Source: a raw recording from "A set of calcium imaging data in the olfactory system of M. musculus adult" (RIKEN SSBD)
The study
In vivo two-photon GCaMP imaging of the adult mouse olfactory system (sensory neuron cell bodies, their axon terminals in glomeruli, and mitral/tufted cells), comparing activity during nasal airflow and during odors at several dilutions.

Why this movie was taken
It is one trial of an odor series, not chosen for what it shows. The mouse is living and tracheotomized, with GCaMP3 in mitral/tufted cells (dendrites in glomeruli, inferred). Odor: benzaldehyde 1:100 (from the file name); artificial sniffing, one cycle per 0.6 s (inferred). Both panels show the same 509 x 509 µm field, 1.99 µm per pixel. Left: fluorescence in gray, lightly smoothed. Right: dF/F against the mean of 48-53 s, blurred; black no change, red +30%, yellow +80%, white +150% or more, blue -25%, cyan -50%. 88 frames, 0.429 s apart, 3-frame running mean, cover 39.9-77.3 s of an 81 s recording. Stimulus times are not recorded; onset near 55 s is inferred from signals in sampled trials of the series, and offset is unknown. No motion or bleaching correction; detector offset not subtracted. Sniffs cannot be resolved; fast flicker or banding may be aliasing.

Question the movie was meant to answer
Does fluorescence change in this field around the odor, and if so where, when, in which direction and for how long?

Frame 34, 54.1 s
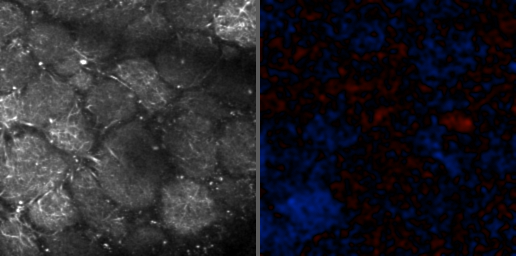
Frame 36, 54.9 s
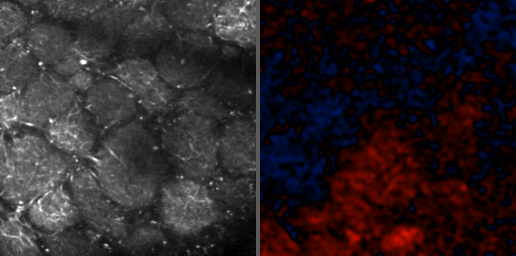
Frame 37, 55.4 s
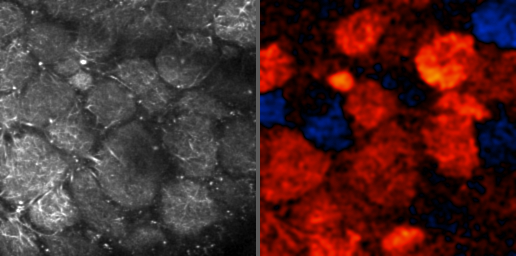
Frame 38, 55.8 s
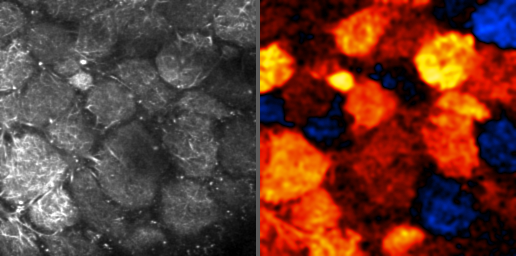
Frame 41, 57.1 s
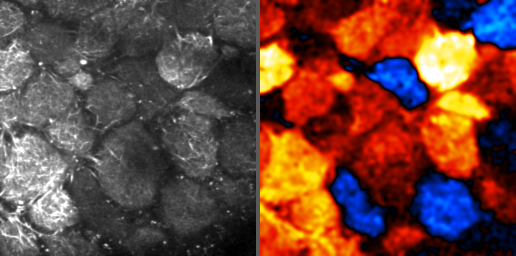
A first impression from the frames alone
A small tuft domain fires alone before odor, outlasts its neighbours during odor, and escapes the undershoot. Seen: in the close-ups the brief rise at 53.7-54.1 s lies on the same place as the band that stays near 60-70% until about 67 s, rather than on the upper portion, which refines the notes. Tufts above it decline earlier and those below much earlier. After offset the upper portion falls about 15-20% below reference while the band's position stays near reference. Inference: the band is an independent unit, either a thin glomerulus cut by the focal plane or a tuft compartment driven by a different cell. If so, stronger late excitation does not by itself produce an undershoot.

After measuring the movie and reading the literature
A thin odor-responsive band beside a fading glomerulus
In one field of one mouse's smell center, a band about 30 by 55 micrometers stays active throughout an odor in 3 of 3 trials while the tissue touching it on one side fades within seconds; it is most likely a small separate glomerulus, but one image plane and one odor cannot prove that.

What would settle this, a z-stack, labeled receptor axons or more odors, is not available, and my test for optical overlap between neighbors was inconclusive. The claims below cover one band in one field, three trials of one odor.

Mitral and tufted cells send dendritic tufts into glomeruli, each normally one functional unit. The first reader noticed a thin band of tufts that seemed to behave alone.

The band is real. It is about 55 by 30 um, lies under a dark gap, and appears in the same place in 3 of 3 trials. It holds 80-100% through the odor, late/early ratio 0.98-1.05, while the upper portion sags to 0.56-0.67 and the lower tufts to 0.08-0.38.

Three parts of the description fail. The band does not outlast the upper portion in any trial: they fall together within 0.1 s. Lacking an undershoot is shared with the lower tufts; the upper portion, at -22 to -26%, is the exception. The lone pre-odor rise is local but occurs at that time in 1 of 3 trials, and 8% of same-sized patches show one as large. Trial 3 has a similar one-frame rise at 41.2 s, trial 1 none.

Processing is unlikely to have made the band. The 3-frame mean lengthens brief events, so it bears on the rise, not on a 12 s plateau. Drift is at most 0.3 px, and a 0.5 px shift makes at most 0.5% false change in the band. Display smoothing would blur the border, not create it. The detector offset was not subtracted, so percentages may be too small; choosing another baseline window was not tested.

Before odor, a correlation map seeded in the band outlines the same patch as the late response. Correlation with the upper portion averages near zero but varies from 0.34 to -0.26; with the lower tufts it is 0.41-0.55. So the refutation criterion, full correlation, is not met, but neither is independence from below. That coupling is not distinctive: 11-13% of matched boxes elsewhere reach it, and shift and cross-trial controls are marginal. There is no dark gap on the lower side.

I infer a small separate glomerulus or the edge of one (about 60%). The main rival is a domain within one lower glomerulus (about 28%). Cause and anatomy are untested. The nearest paper opened, PMC6265328, reports microdomains in about 5% of glomeruli on the sensory-axon side; an output-side domain defined by time course would be new only if that rival is right. Different time courses between glomeruli are ordinary (PMC8059884). The source paper could not be read.

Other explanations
1. Compartment of the lower glomerulus, or a mixed glomerulus with a second receptor input, about 28%. For: no visible septum; lower-tuft seed correlates across the whole band and falls to zero only at the dark gap. Against: sharp functional border. The coupling is not distinctive: 11-13% of boxes of the same size and spacing elsewhere, with dissimilar odor responses, reach the observed mean r of 0.50 (this null includes boxes that straddle borders, which raises it). Five of six cross-trial pairings are at or below zero but one is 0.50, and circular shifts reach 0.47, 0.25, 0.58 against 0.49, 0.37, 0.67.

2. Part of the upper glomerulus with a vessel shadow between, about 5%. Against: different slope and post-odor level in 3 of 3; pre-odor r with upper varies in sign, 0.34, 0.15, -0.26, average near zero.

3. Tuft of one cell, about 5%. Left and right halves correlate at 0.88 before odor, which allows it, but the signal fills the area.

4. Motion, smoothing or aliasing, about 2%. A 0.5 px shift makes at most 0.5% false change in the band and 1.1% in the upper ROI.

For the pre-odor rise: one spontaneous event or a chance fluctuation; undecided.

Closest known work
- PMC6265328 (passages opened): nearest. Two-photon imaging of sensory axons shows glomeruli split into contiguous functional microdomains, 4.8% of glomeruli in OMP+/- and 4.8% in OMP-GCaMP3 mice. Same: distinct contiguous domains inside one apparent outline. Different: presynaptic, many odors, a second depth, receptor labels. Left as new, only if the band is truly inside one glomerulus: a mitral/tufted-side domain separated by odor time course.
- PMC5890244 (passages opened): sister mitral/tufted cells of the M72 glomerulus differ in timing. Cells, no spatial domains.
- PMC6597857 (passages opened): distinct inhalation-linked timing among neurons of one glomerulus. Somata, not tuft domains.
- PMC8059884 (passages opened): sustained, adapting and suppressed responses already in glutamate drive to glomeruli. Explains ordinary differences between neighbors.
- PMC11908152 (passages opened): excited and suppressed mitral/tufted glomeruli in one field. Between glomeruli.
- PMC6325062 (passages opened): mitral dendrites connect to nearest glomeruli. Anatomy only.
- PMC8270923 (abstract only): differing activity within glomeruli of Xenopus larvae. Presynaptic.

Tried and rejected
- Withdrawn: my earlier point that a constant pre-odor coefficient (0.41-0.43) favors optical overlap. With the jackknife it is 0.51, 0.44, 0.41 with SE 0.20, 0.20, 0.09, so the closeness is uninformative.
- Overlap test during odor: the lower-trace coefficient ranges from -0.09 to 1.33 depending on the baseline curve allowed. Undetermined, so the trace after subtracting 0.42 of the lower one is not used.
- Withdrawn: the simple block-pair comparison (r 0.34 against a mean of 0.13) as evidence for a shared unit; the geometry-matched null is less favorable.
- First test of the pre-odor rise was spoiled by detrending through the odor response and redone on pre-odor frames.
- Flicker phase differs by about 10-20 degrees between ROIs, but scan rows differ in time; not interpreted.
- Undershoot independent of late excitation: band and upper are about equal late here (0.83 and 0.81 at 64.4 s) yet differ afterward, probably because they are different glomeruli.

